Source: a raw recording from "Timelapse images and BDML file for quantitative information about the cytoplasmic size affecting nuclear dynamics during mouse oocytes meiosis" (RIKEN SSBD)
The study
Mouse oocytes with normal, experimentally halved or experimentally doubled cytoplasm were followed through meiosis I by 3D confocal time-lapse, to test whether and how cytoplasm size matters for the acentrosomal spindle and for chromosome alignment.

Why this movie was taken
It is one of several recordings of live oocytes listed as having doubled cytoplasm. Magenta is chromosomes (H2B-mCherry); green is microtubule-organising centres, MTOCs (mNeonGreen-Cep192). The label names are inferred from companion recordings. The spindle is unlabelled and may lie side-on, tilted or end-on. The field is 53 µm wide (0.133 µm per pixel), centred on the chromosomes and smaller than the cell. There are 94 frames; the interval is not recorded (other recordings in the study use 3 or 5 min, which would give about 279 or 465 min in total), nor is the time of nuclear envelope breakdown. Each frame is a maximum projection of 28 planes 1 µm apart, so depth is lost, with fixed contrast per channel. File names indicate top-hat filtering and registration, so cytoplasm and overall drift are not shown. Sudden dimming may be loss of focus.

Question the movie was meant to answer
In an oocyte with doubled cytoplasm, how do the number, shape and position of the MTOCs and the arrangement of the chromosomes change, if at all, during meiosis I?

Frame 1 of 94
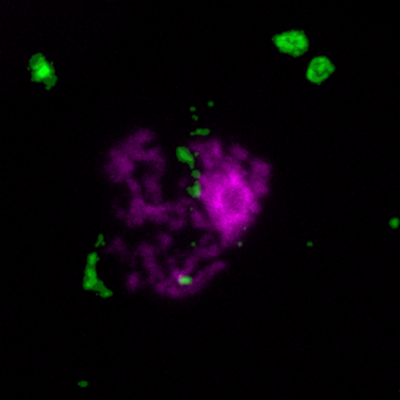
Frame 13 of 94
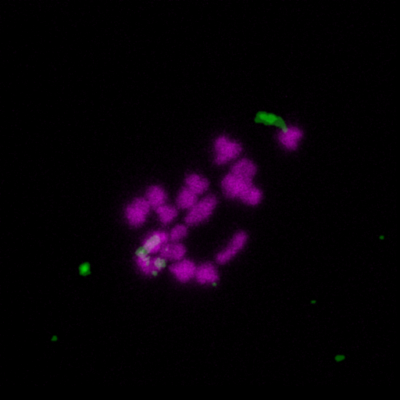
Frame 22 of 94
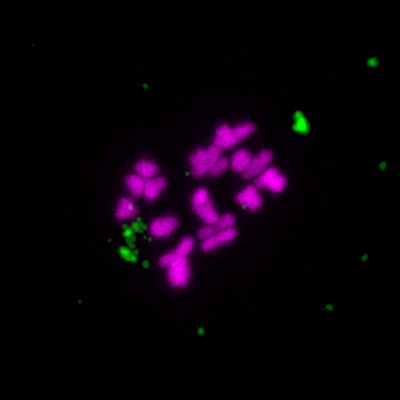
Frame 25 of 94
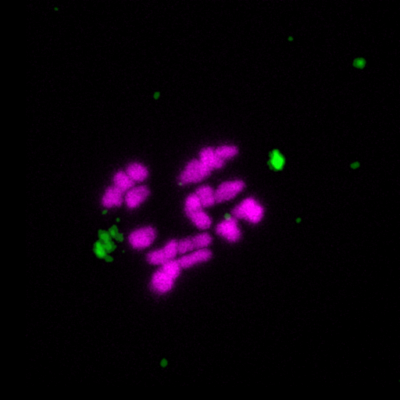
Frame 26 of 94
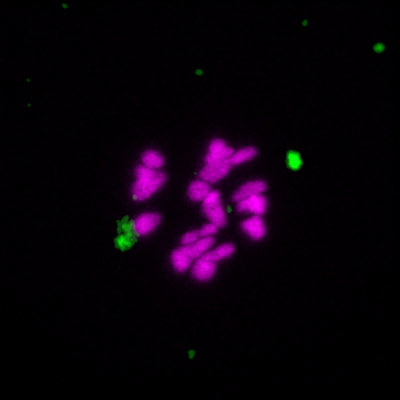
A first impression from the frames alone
The chromosome mass appears to travel several µm through the cytoplasm right after envelope breakdown, with the big MTOCs acting as fixed markers. Seen: between about frames 1 and 8, the lone large MTOC and one of the paired ones shift the same way in the chromosome-centred field, by roughly 7-8 µm, and keep about the same spacing (about 33 µm). The lone one continues the same way to frame 11. My notes said these MTOCs leave without joining. Their shared movement fits the reverse: the chromosomes move away from a nearly stationary set of MTOCs. Established: actin can move nuclei and chromosomes in mouse oocytes. Inference: chromosomes may be carried away from some MTOCs just when capture should occur, which could help explain why these MTOCs are never incorporated. One-sided chromatin collapse could shift the tracked centre by part of this distance, and the pair is clipped at the field edge by frame 8.

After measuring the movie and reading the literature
Chromosome mass shifts past nearby cytoplasmic structures
In one mouse egg cell with doubled cytoplasm, the chromosome mass shifts about 5 µm relative to five nearby cytoplasmic structures between the first two frames, seen in a flattened image, but these structures also move on their own and the cause is untested.

What cannot be tested comes first. Depth, cell outline, frame interval and actin were not available, and no other movie has enough outer markers for a fair comparison. The claim concerns one frame step in one cell (1 of 5 movies).

At envelope breakdown, condensing chromosomes and nearby MTOCs come to share the cytoplasm. The first reader saw large cytoplasmic MTOCs shift in a chromosome-centred field and proposed that the chromosomes travel while the MTOCs stay put.

The displacement exists. The lone large MTOC moves 7.8 µm in the field between f1 and f8, and its distance to one pair member stays within 31.8-34.3 µm in the frames measured. The field is re-centred between frames, however, and against the chromatin the shift is 4.7-7.7 µm depending on definition. It is not steady travel: most falls in f1→f2, then there is no net gain until f8-f11.

In f1→f2, 5 of 5 confidently linked outer objects, on several sides of the nucleus, shift up and right relative to chromatin, by 3.7-6.2 µm against its centroid. Their mean is 4.3-5.4 µm across five definitions. All four chromatin edges shift down-left, at six thresholds. Simple one-sided shrinkage does not explain that, and stage re-centring moves both channels together.

My rechecks also weakened the case. An apparent sub-pixel agreement of three markers used the midpoint of the pair, whose members moved differently. The individual steps differ with an SD of 8-9 px; only two objects agree closely. Several tiny spots near the nucleus had no partner at the shared step. A maximum projection could turn a tilt of the cell into such a shift, and objects at different depths would then move by unequal amounts, as seen.

After f2 the fixed-marker idea fails. The pair separates from 5 to 10 µm, and the lone MTOC and lower spot approach by 8 µm. Measured from the lone MTOC, f4-f7 chromatin is 96-100% inside its original hull; measured from the lower spot, half or more is outside by f6-f7. The later retreat rests on one MTOC.

I judge a brief relative displacement about as likely as all rivals together (0.5). Long travel through stationary cytoplasm is not shown. Cause is untested, including actin, envelope collapse, flow or recentring after fusion. No evidence links the step to MTOC capture; a large green body outside the spindle at f85-89 is of unknown identity.

The nearest opened work shows actin-based centring of nuclei and droplets over hours (PMC7054987). What remains new is only a possible fast single step. The source paper could not be read. Raw stacks with the cell outline would decide.

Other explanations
1. Out-of-plane tilt with markers at a different depth from chromatin (about 0.2). For: maximum projection; large spindle turns later in this movie; unequal marker steps are what differing depths would give. Needs roughly 30° per 10 µm of depth difference (my estimate). Against: the markers lie on several sides and would all need a depth offset of the same sign. Not excludable.
2. Uneven chromatin collapse or redistribution (about 0.15 as main cause of f1→f2; larger for f2→f7). For: in the M1 frame, f4-f7 chromatin stays inside its f1 hull; upper and right edges move more than lower and left ones at most thresholds. Against: in f1→f2 all four edges move the same way.
3. MTOCs moving individually (about 0.15 for f1→f2; main cause afterwards). For: unequal steps in f1→f2 and changing spacings; dynein-dependent movement of cytoplasmic MTOCs is described (PMC4501430). Against: 5 of 5 share one direction from different sides of the nucleus.
4. Stage re-centring or registration: moves chromatin and markers together, so cannot make the relative shift unless channels were registered separately, which the record does not suggest. It does contaminate the raw 7.8 µm field figure.
5. Focus change: magenta falls to f9 in L10, but L5 and L4 dim at similar frames, so it is not specific evidence for depth movement.

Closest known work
Nearest opened: PMC7054987 (passages read). Actin-vesicle activity centres nuclei and oil droplets in mouse oocytes, also in meiosis I. Same: large objects, including the nucleus, move through oocyte cytoplasm. Differs: hours-long, referenced to the cell centre, normal-sized cells. Left as new: only a possible 5 µm single-frame step at or near envelope breakdown in one doubled oocyte.
PMC10014578 (passages read): actin cables cluster chromosomes after envelope breakdown in human and pig oocytes, 0.43 µm/min in pig; mouse oocytes are said not to form such a cluster. Differs: towards the nuclear centre, not a net shift.
PMC6959240 (passages read): formin-2 drives the first phase of spindle migration, tracked by chromosomes. Differs: later stage.
PMC4501430 (passages read): MTOC stretching, fragmentation and recruitment from cytoplasm. Differs: no chromatin displacement in the passages read.
PMC8792328 (Londoño-Vásquez 2022, not openable; cited in PMC13588283, passages read): cytoplasmic MTOCs regulating spindle positioning; M1 and the pair may belong to this class.

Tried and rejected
M1 alone as landmark: rejected, other objects move relative to it. Sub-pixel agreement of three markers and its chance estimate: withdrawn, because the pair members move differently and only their midpoint agrees, and the three were chosen after inspection. Automated coherent-shift voting: missed the f1→f2 step (edge-clipped and merged markers), though it found steps at L10 f17-18 and f19-20 where chromatin moved to within 1.3-2.2 µm of the markers. Dimming as depth movement: not specific. Permanent exclusion of M1 and the pair: not testable, as they leave the field; a large green body lies outside the spindle at f85-89, identity unknown. Displacement as cause of failed capture: no evidence here.

